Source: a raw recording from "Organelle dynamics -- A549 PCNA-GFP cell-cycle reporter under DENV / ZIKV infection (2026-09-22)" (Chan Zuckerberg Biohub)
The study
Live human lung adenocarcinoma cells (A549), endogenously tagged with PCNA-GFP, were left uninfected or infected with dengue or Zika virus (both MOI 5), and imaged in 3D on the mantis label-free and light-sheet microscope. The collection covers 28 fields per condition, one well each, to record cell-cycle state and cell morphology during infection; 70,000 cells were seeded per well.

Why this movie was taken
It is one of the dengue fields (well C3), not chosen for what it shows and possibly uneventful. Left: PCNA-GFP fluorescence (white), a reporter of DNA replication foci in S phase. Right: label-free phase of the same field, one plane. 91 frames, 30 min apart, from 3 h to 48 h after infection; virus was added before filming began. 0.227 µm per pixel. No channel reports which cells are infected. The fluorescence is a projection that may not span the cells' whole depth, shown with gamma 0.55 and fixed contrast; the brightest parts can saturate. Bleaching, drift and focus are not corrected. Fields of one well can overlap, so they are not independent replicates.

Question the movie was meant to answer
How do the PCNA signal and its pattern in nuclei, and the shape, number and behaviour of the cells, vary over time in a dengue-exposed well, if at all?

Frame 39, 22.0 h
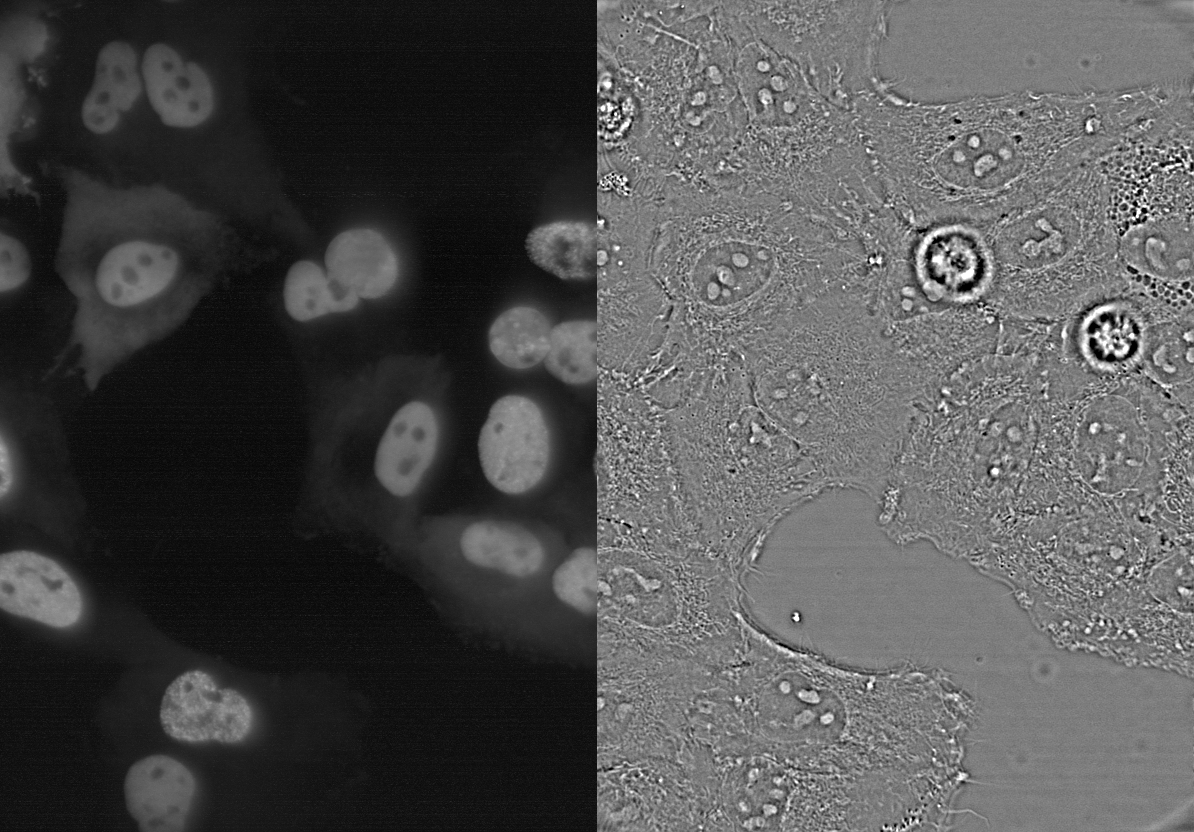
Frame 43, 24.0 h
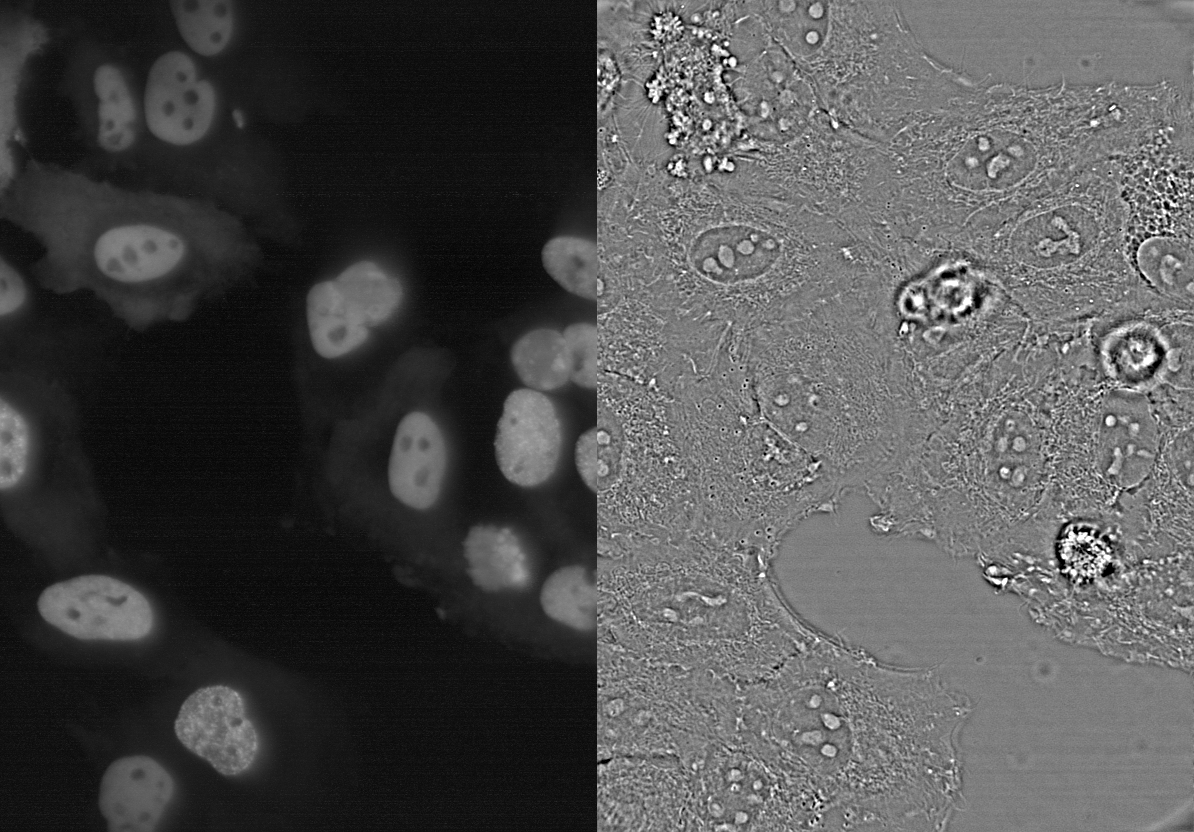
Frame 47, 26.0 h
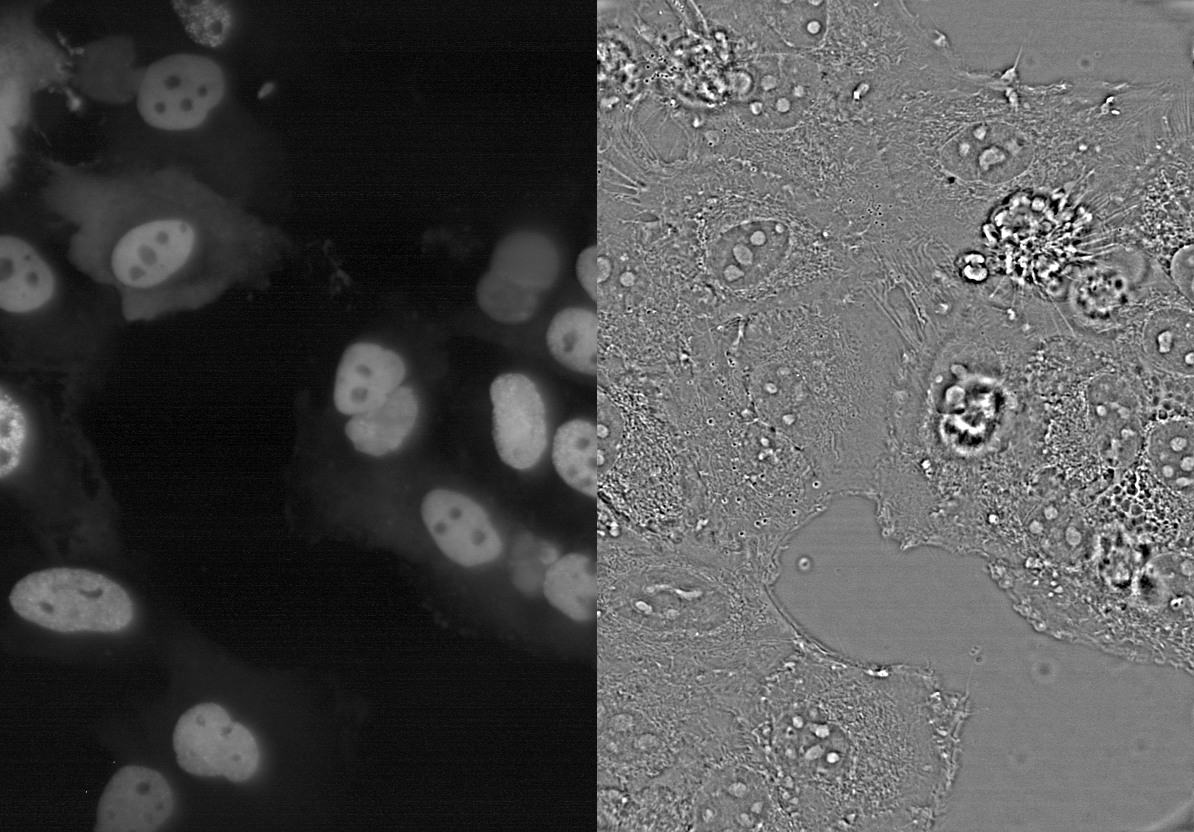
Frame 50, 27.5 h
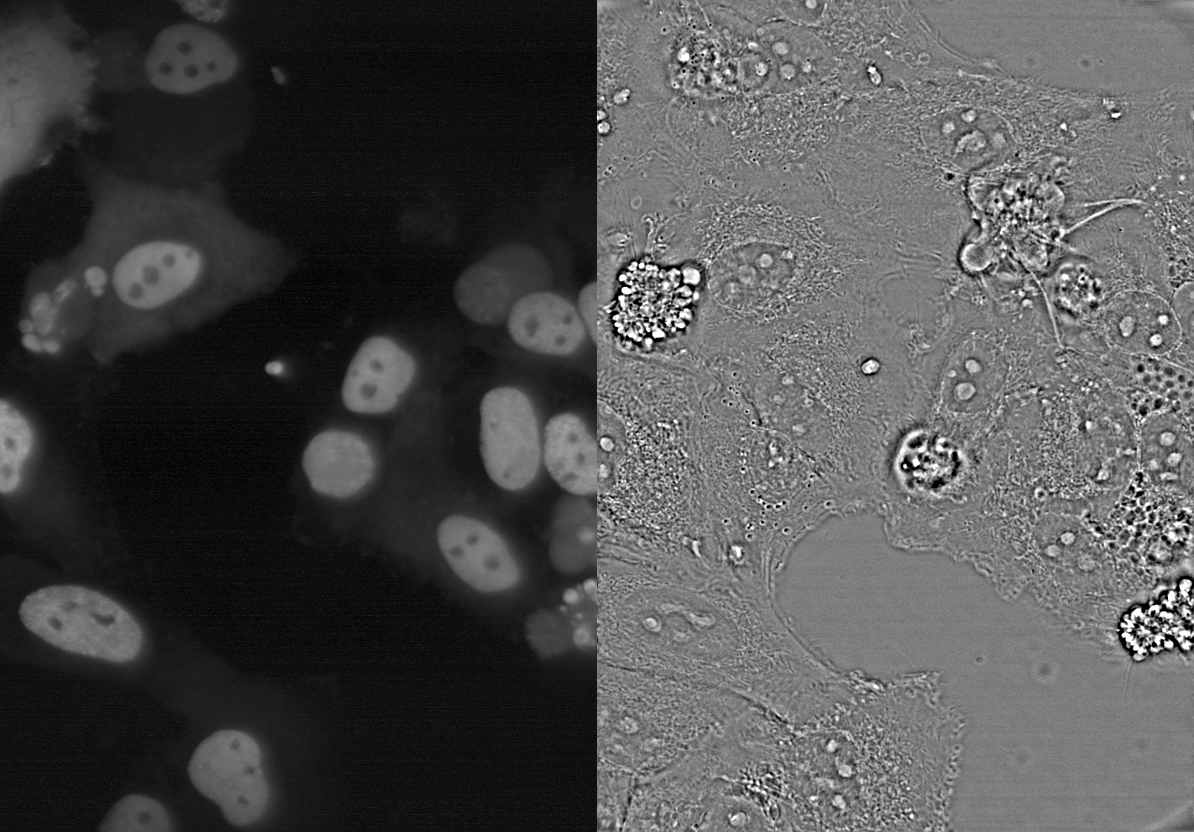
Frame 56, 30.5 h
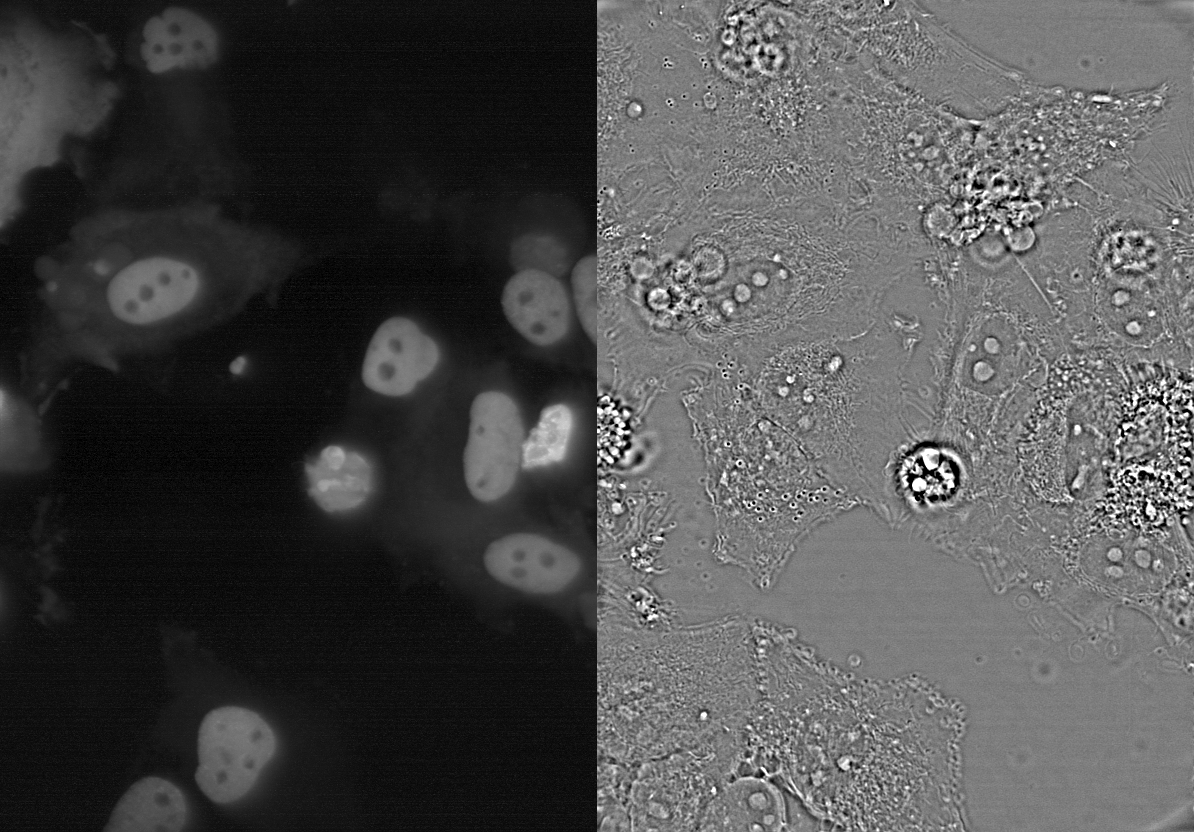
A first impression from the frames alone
Completed S phase is followed by 12-14 h without mitosis, where early cells needed 1.5-3 h. Seen: cells finishing replication before 14.5 h divided within about 3 h. Those finishing from about 22 h did not divide: two died after about 12-13 h and one left view after about 14 h. Inference: G2 delay or exit from the cycle. It coincides with the period of deaths, so infection or DNA damage is plausible, but there are only three cells and their S phases may not have been complete.

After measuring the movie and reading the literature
Some dengue-exposed cells seem to stop copying DNA early
In three fields of one dengue-exposed well, nine tracked nuclei lost their DNA-copying spots without the large-spot pattern that normally ends copying, and none of the nine was seen to divide for at least 12 hours, so they probably stopped partway, although DNA content was not measured.

What could not be tested comes first: no channel shows DNA content, DNA synthesis or infection, and there is one well per condition. Incomplete replication and its cause are therefore inferred.

The first reader saw three nuclei in a dengue field leave S phase and not divide. All three indeed did not divide. But none of the three shows the large late-S foci that mark the end of replication, so 'completed S phase' is unsupported.

In uninfected cells PCNA granularity is stereotyped: a jump at S entry, a fine-grained plateau, a climb to large bright foci that vanish in one or two frames, then mitosis after 1.5-7.5 h, in 20 of 20 followed cells. Ten mock S phases seen from start to end lasted 12.5-16.5 h. Twelve of the 20 left S after 22 h and all divided, so filming time alone does not explain the block.

Across three dengue fields nine nuclei lose foci at about 15-27 h without the late climb, and 0 of 9 divide while followed, 12-33 h. In eight with a visible onset, foci lasted only about 1.5-11 h. In the main cluster nucleus fine foci return for about 1.5 h, weakly, 5.5 h after being lost. By contrast six of eight dengue cells that reached the late pattern divided.

Could the images produce this? The fluorescence is a projection that may miss part of the cell, but neighbours keep sharp foci in the same frames, nucleoli stay crisp in the smooth nuclei, and mean PCNA across the drop is 0.88-1.03 of before. Late foci in mock cells usually last several frames, so 30-min sampling should not skip them. Saturation can hide the late climb: it did in two of 21 mock exits, whose peaks (0.13, 0.16) overlap the nine; the main and C_3_0061 nuclei counted here were not saturated.

Evidence against a simple account: one nucleus is intermediate (C_3_0002 t3), two keep residual granularity (0.07-0.08), some fade gradually, loss times are spread, and two of eight dengue cells with a late pattern also failed to divide, so a G2 block probably coexists. The Zika field is mixed.

The best reading is premature loss of S phase in some cells of this well, about 0.75; infection as cause about 0.65; mechanism untested. The nearest opened paper shows PCNA foci dissolving and reforming with nucleotide depletion (PMC11765805); RNase L activation by dengue in A549 (PMC8177694) is one possible upstream event. S-phase arrest by other RNA viruses is in abstracts I did not open. I found no report of this live PCNA behaviour with dengue, in a search limited to open-access titles and abstracts; the record has no paper.

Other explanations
1. Completed S then G2 arrest (the reader's). For: 2 of 8 dengue cells with a late pattern did not divide (C_3_0002 t4 died at 6 h; C_3_0061 t3 about 29 h, though its GFP spread into the cytoplasm at frames 51-52, so NEBD without division is possible), one divided late (6 h), and Zika t8 stayed undivided about 20 h. Against for the nine: no late pattern, short foci period, returning foci in one. About 0.2 as the main account.
2. Very slow residual replication below the index's sensitivity. For: residual 0.07-0.08 in two nuclei. Cannot be excluded without EdU; it is a milder form of the same explanation.
3. Focus, projection, saturation or bleaching. Against: see full report. About 0.05.
4. Well, crowding or light effect without virus. Against: mock divides to the end. One well, so not excluded; about 0.15.
5. Pre-apoptotic PCNA loss. Against: four nuclei survive 26-33 h. For: four others die or appear to die 12-19 h after first loss, so it may contribute.

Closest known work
Nearest opened: PMC11765805. Live PCNA imaging under hydroxyurea: foci dissolve into the free nuclear pool within about 5 min when DNA synthesis is cut and restart when nucleotides return. Same: foci loss in mid S, possible return. Differs: drug, no virus, and in its 1 h HU washout test all cells progressed. Left as new: such loss in a dengue-exposed culture, with no division afterwards in nine of nine nuclei.
PMC8177694 (opened in passages): DENV-2 in A549 activates RNase L in most but not all infected cells. Same virus and line; no cell-cycle readout in the passages read.
PMC9093132 (opened in passages): Zika in neural progenitors, DNA damage and unscheduled mitotic entry; opposite direction.
Abstracts only, not opened: PMC10653888 (PKR response in dengue/Zika; translation arrest only with DENV4); PMC9469085 (Neospora, S-phase arrest with PCNA S-subphases); PMC9235186 and PMC9937006 (S-phase arrest by a picornavirus and a coronavirus, so S arrest by an RNA virus is a known kind); PMC5464964 (PCNA reporter).

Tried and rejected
The reader's 1.5-3 h baseline was replaced by 1.5-7.5 h from mock cells. 'Completed S' was tested by the late pattern and rejected for the three named cells. A claim that loss is timed by infection was dropped: it rests on three nuclei of C_3_0061 and loss times span 12 h. Not scored: main t6 (died as foci faded), main t11, t20 and t27 and mock C_2_0046 t6 (frame edge); C_3_0061 t1 and t8 are parts of one nucleus, counted once. The ratio to plateau is invalid for C_3_0002 t10 (2.29, its plateau window lay before S). Mann-Whitney on the final index, 21 mock vs 11 non-dividing dengue, p = 0.0006, is descriptive only: grouped by outcome, not independent. In a check a folder glob picked up an unopened sandbox folder ('other3'); its tracks were discarded unseen and a check ran the Zika movie instead.

